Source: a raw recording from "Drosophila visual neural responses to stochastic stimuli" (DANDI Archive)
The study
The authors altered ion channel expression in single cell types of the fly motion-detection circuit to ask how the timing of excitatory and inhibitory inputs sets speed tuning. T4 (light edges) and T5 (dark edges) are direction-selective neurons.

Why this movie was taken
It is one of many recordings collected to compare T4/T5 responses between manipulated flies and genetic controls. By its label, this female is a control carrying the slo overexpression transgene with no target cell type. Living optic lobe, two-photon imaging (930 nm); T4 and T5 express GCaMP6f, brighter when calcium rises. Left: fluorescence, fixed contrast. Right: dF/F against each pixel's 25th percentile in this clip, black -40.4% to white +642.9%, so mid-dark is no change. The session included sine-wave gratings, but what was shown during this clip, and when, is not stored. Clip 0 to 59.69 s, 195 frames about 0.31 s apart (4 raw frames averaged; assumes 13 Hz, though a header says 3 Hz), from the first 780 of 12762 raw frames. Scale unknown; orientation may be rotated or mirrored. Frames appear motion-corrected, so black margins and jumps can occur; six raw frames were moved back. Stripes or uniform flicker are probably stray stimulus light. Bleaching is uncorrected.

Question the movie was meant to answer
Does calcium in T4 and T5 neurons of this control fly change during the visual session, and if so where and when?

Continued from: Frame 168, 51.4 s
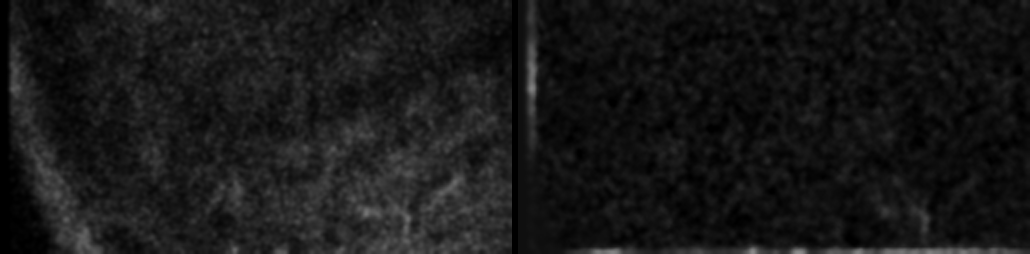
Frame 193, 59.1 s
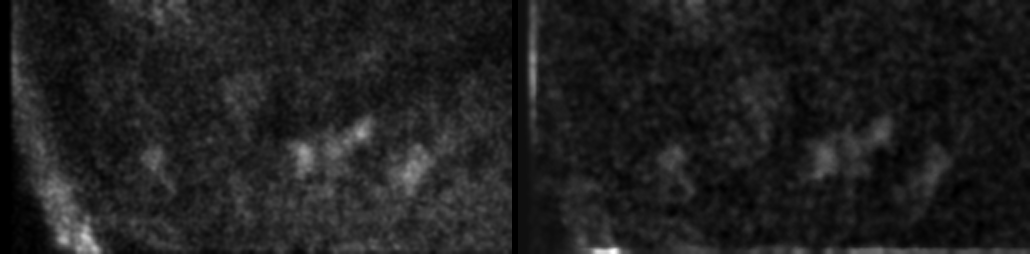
T4/T5 neurons stay quiet for about five seconds, then respond again, with deep processes active before groups nearer the curved tissue edge. From 52.6 to 56.6 s the neuropil is near baseline, apart from faint strands deep at the margin around 53 to 56 s. A lumpy deep cluster starts to rise at 56.9 s and is bright by 57.8 s, with weaker mid-field patches. By 58.5 s the cluster has dimmed almost in place, the mid-field patches have strengthened, and groups nearer the edge and at the upper margin have switched on; all weaken by 59.1 s. That fits drive leaving one set of terminals as it reaches others, but the overlap is longer than in the sweeps and closely resembles the bands and patches of 8.3 to 10.5 s.

Response episodes have now begun near 8.0, 20.5, 32.3, 45.2 and 56.9 s, about 12 s apart. Other control flies also restart at about 56.5 to 57 s, so the recurrence probably reflects a repeating visual stimulus, still without stored timing.

The edge base and a thin curved process beside it brighten at 57.2 to 58.8 s, as they did near 8 to 10 s. The tissue was at nearly the same place, but the base was dim, in the preceding quiet seconds, so calcium there is more likely than movement.

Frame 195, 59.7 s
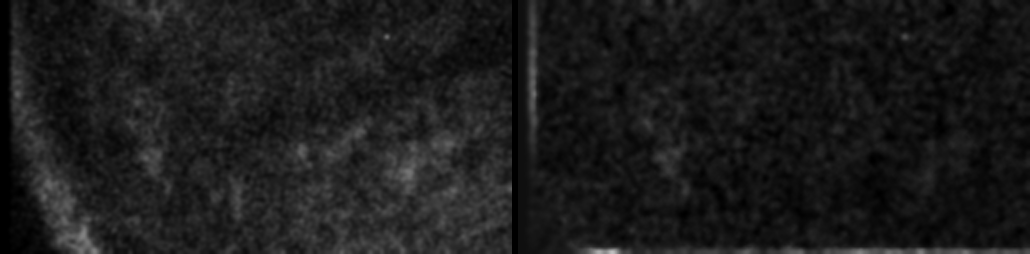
T4/T5 calcium now clears from the mid-field and deep terminals, and only the group nearer the curved tissue edge stays weakly raised as the clip ends. Within the mid-field patches, the lobe on the edge-facing side loses most of its dF/F by 59.4 s. The knob on the deep side outlasts it slightly but is at baseline by 59.7 s, and the upper patches fade too. Dim raw fluorescence remains along the mid-field and deep paths and the edge hardly moves, so ending drive and calcium removal explain this better than a sideways slide. A small depth drift may sharpen the loss.

The edge-side group also dims but persists longest, which fits deep-to-edge drive, though the clip stops before any further recruitment could show.

Over the minute, this control's T4/T5 calcium rises in local episodes that begin about 12 s apart, several of them ordered sweeps, and returns to baseline between them. Three of four other control flies show episodes at matching clip times, so visual drive is likely, although the stimulus itself is not stored.

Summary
T4 and T5 neurons compare excitatory and inhibitory inputs arriving with different delays, which makes them direction-selective; in other work, their axons form topographic lobula plate layers, one per cardinal direction (PMC5047565). Here GCaMP6f reports calcium in their processes, mostly near baseline between episodes that begin about 12 s apart (near 8.0, 20.5, 32.3, 45.2 and 56.9 s). Two oblique bands responded for about 2 s from 8.0 s and again, with much the same pattern, at 56.9-59.4 s. Activity swept from the tissue edge to deep processes at 11.1-13.2 s and 23.4-25.8 s, and from deep processes toward the edge at 32.3-34.8 s and 45.5-47.7 s. The edge band joined the stronger sweeps, brightening along its length. Weaker local events came at 14.2-15.7, 16.6, 20.3-21.5 and 36.6-37.5 s. A pattern crossing visual space over retinotopic processes probably explains the sweeps; calcium need not pass between cells.

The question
Yes, calcium changes, in discrete groups of processes rather than across the whole neuropil. The best evidence is the bands at 8.3-10.5 s and the four sweeps, in which activity crosses a third to two thirds of the field while the tissue edge moves by about 2 to 3% of its width or less. Outlines at 12.0-12.6 s and 34.5 s are unreliable because frames were displaced, but the order is not. Three of four other control flies were active at the same clip times, and their sweeps ran in matching order wherever they were clear; the fourth had weak signal and slow drift. A shared visual stimulus is therefore likely, though its identity is unknown. The movie answers when and where in the field, but T4, T5 and layers cannot be separated, and one control cannot show an effect of slo.

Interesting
1. Neighbouring groups responded in opposite orders: edge-to-deep at 11.1-13.2 and 23.4-25.8 s, deep-to-edge at 32.3-34.8 and 45.5-47.7 s. This could reflect patterns crossing a retinotopic map in opposite directions, with the overlapping bands at 8 and 57 s driven by motion along another axis. Confidence is high for the order, moderate for retinotopic drive, low for the third axis. Aligning responses to stimulus records and mapping receptive fields would test it.

2. The tissue edge brightened from upper part to base at 11.7-12.3 s and from base to upper part at 33.8-34.8 s, rising about two- to fourfold. It may be a second retinotopic T4/T5 layer rather than background. Confidence is moderate, since the tissue also shifted. Anatomical labelling and receptive field mapping of the edge would test it.

3. The deep chain fired again after two sweeps had passed (15.1 and 16.6 s; 34.8 and 36.9 s). Another feature of the pattern, a second direction or spontaneous activity could re-drive it. Confidence is moderate for the events, low for the cause. Sparse labelling with single moving edges would separate these.

